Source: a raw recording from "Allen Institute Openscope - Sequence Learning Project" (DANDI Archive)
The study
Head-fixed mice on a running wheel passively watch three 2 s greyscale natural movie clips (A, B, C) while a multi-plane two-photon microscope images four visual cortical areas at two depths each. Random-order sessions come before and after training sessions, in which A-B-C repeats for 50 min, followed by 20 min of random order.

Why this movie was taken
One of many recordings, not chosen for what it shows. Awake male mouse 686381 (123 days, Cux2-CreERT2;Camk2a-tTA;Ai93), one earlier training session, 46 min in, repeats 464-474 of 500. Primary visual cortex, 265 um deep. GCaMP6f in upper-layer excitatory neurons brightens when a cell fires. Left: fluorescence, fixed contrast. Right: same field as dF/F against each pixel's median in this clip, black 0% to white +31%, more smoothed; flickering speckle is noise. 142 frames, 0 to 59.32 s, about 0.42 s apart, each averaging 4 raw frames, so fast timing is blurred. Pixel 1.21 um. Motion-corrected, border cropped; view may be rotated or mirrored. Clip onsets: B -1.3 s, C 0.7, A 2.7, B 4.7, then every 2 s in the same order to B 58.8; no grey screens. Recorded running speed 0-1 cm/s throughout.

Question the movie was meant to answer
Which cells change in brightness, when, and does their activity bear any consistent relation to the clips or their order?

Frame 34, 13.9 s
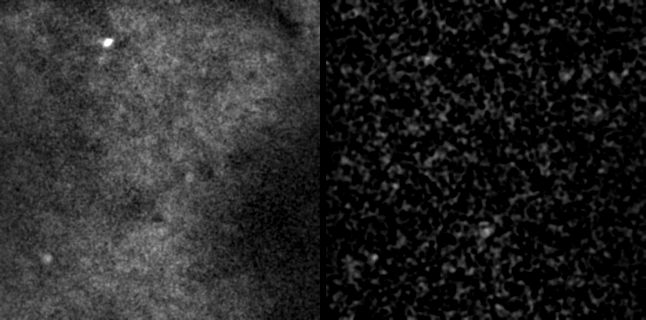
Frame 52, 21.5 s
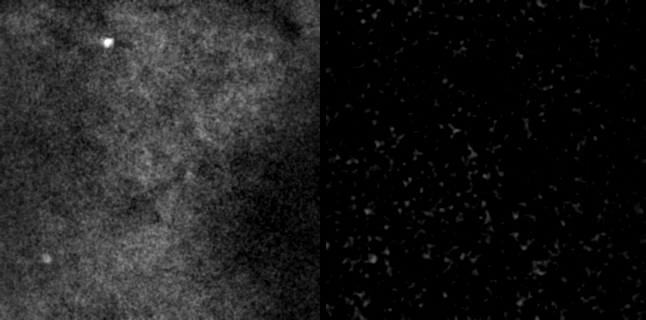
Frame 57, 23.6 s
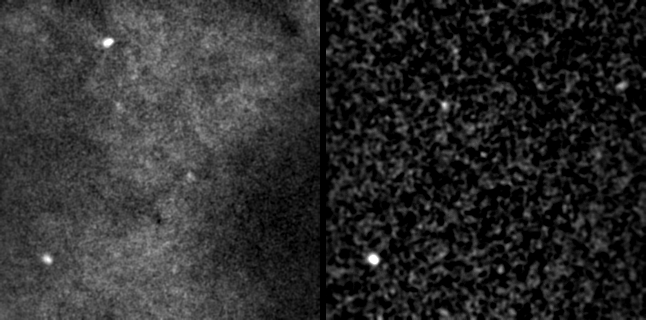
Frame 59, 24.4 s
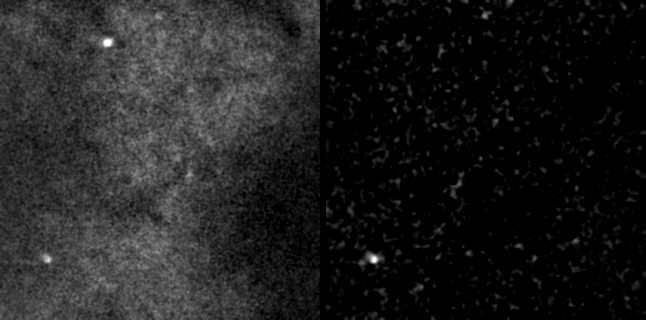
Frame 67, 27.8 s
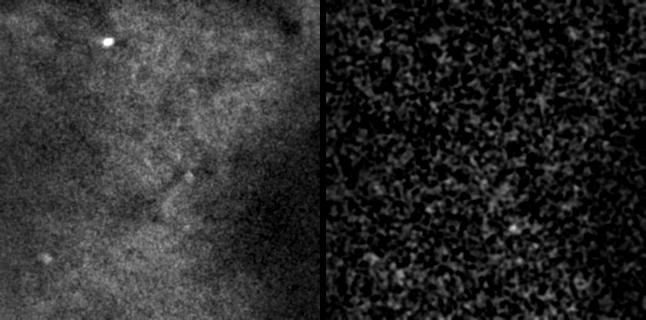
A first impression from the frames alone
One neuron fires for seconds on three consecutive A-to-B passes, then almost stops. Seen: a brief flash at 4.6 s, then activity across A-to-B at about 10.1-12.2 and 16.4-19.8 s and from 22.3 s through C to about 26.9 s. It is flat on the next two passes, weak at 40.8 s and short at 45.9 s. Each strong response starts in late A, but they last different times and the last runs through C. Inference: the clip may set when firing starts, while a slower excitability or network state sets whether it starts and how long it lasts. Learned anticipation of B, adaptation and chance clustering remain possible. The return at the same site argues against permanent loss from the plane.

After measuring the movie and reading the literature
A movie-timed neuron responds strongly, then mostly lapses
While a mouse watched the same three clips over and over, one visual-cortex neuron brightened late in clip A on six of nine complete passes, with three strong, slowly fading responses in a row and then mostly weak or missing ones, although its resting glow and the focus stayed steady.

First, the limits. The tests that would decide this, the full 500 repeats, pupil size and a random block from the same session, could not be run. Two available checks went against a fixed link to clip A: four days earlier, in random order, the likely same cell answered none of five complete A clips and fired once late in C, and nine days later its site was silent.

What is seen is one cell. It brightens late in clip A on six of nine complete passes. Responses grow from 26% to at least 65, 81 and 68%, then come two passes with no new response, then 16%, 30% and nothing. Strong peaks are clipped, so they are lower bounds. "Almost stops" is slightly too strong, since the cell returns twice.

The six onsets fall 0.65-1.93 s into A. Chance gives such tight timing about 0.3% of the time, but other settings give p of 0.04-0.07. Locking is likely, not proven.

Duration is mixed. The strong responses take 1.3-2.1 s to halve, against 0.4-0.8 s for 30 responses in six comparison cells. A brief flash in the same cell halves in 0.4 s, and extra rises during C survive a slow decay model, so some firing probably continued in the third pass. But an isolated event at the matched site on another day also fades slowly, so slow calcium clearing may explain much of it.

The lapse is not a focus fault: the resting spot stays bright over its surround, and the field shifts by no more than 0.05 px. Nor is a shared state visible in running, global brightness or other sites, although those sites are sparse and pupil is missing.

That a slow private state sets strength and duration is untested. Three strongest of nine passes in a row has an 8% chance, and the cell was picked for it. Among seven locked cells measured alike, two cluster and five do not. Graded or skipped responses are themselves common: they appear in two of three other A-B-C movies.

Averaging four frames blurs onsets but cannot make seconds-long bouts. The short excerpt, however, could make a chance run look special.

The record reports no such result, and no paper on the dataset was found. The nearest known work I opened, PMC8397750, already describes V1 movie responses as timed episodes of variable gain. What remains new is a clear one-cell, pass-by-pass example with unusually long bouts.

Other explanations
Overlapping, so probabilities need not sum to one.
1. Independent pass-to-pass variability, run by chance: about 50% as the account of the run. Three consecutive strongest has chance 0.083; 5 of 7 locked cells show no clustering.
2. Shared arousal or network state: about 15%. Running 0-1 cm/s; onsets at 201 other candidate sites per cycle were 12, 7, 6, 10, 12, 7, 11, 17, 10, with no rise in strong passes; correlation with global brightness 0.01, with the other-site mean -0.27. Many sites are noise peaks and pupil was not available, so this is weak exclusion.
3. Adaptation after strong firing: about 15%. A lapse follows three strong bouts, but responses first grew, and the last passes are silent after weak ones.
4. Learned anticipation of B: about 5%. Onset precedes B, but late-A frames predict the same; 0 of 5 random-order A clips, 3 of them followed by B, evoked it, on another day.
5. Spontaneous bouts with a near-6 s rhythm: about 15%. Intervals 5-7 s and one near three cycles; the 15028 event in C and the setting-dependent phase p favour it somewhat.
6. Focus, motion or display artefact: under 3%.
7. Slow calcium clearing instead of sustained firing: about 50% for most of the duration. For: slow decay of the isolated 15028 event. Against: the same cell's 4.6 s flash halves in 0.4 s, and extra rises survive a 2.5 s decay constant.

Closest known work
Nearest, passages opened: PMC8397750, awake mouse V1 two-photon, repeated natural movies; sparse episodes precise in time (about 0.6 s) with variable rate, more across weeks than within a session. Same: fixed phase, variable gain. Differs, and all that is left as new: one example of the variation pass by pass within a minute, with long slowly fading bouts.
PMC10619982 (passages opened): movie-fields from 0.02 to 20 s, V1 median about 157 ms. Same: movie-locked fields of widely varying length. Differs: one longer movie, trial-averaged spikes.
PMC10849505 (passages opened): V1 layer 2/3 sequence learning, drift of population vectors over 30 min, ramping also at baseline. Differs: 250 ms static elements, population averages.
Abstracts only: PMC8397766 (across-session drift to movies), PMC4534383 (shared gain variability; here no sharing is visible), PMC11076042 (model of drift from slow intrinsic excitability).

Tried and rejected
Could not be run: full 500-repeat onset, duration and shifted-trace tests; pupil; same-session random block; a naive A-B-C V1 movie of this mouse. Came out against or weak: phase p 0.041-0.067 under other settings; clustering absent in 5 of 7 locked cells; 0 of 5 random-order A clips answered, and silence in 15060; slow decay also in an isolated event.
Processing: the excerpt was not chosen for content, but 59 s cannot show whether the run is exceptional. Averaging 4 raw frames blurs onsets by 0.42 s and cannot create 5 s bouts. The movie is a single plane, not a depth projection. The dF/F median baseline was not used for traces. Display clipping hides true peaks and lengthens half times. The surround ring takes up some of the cell's own glow, so strong peaks are underestimated; a wider ring gives 67, 84, 69%.
Focus or drift loss rejected. Cross-day match: vessels register (r 0.83 and 0.69), predicted site about 2.3 px from the active 15028 cell, so identity is likely, not certain (local check).

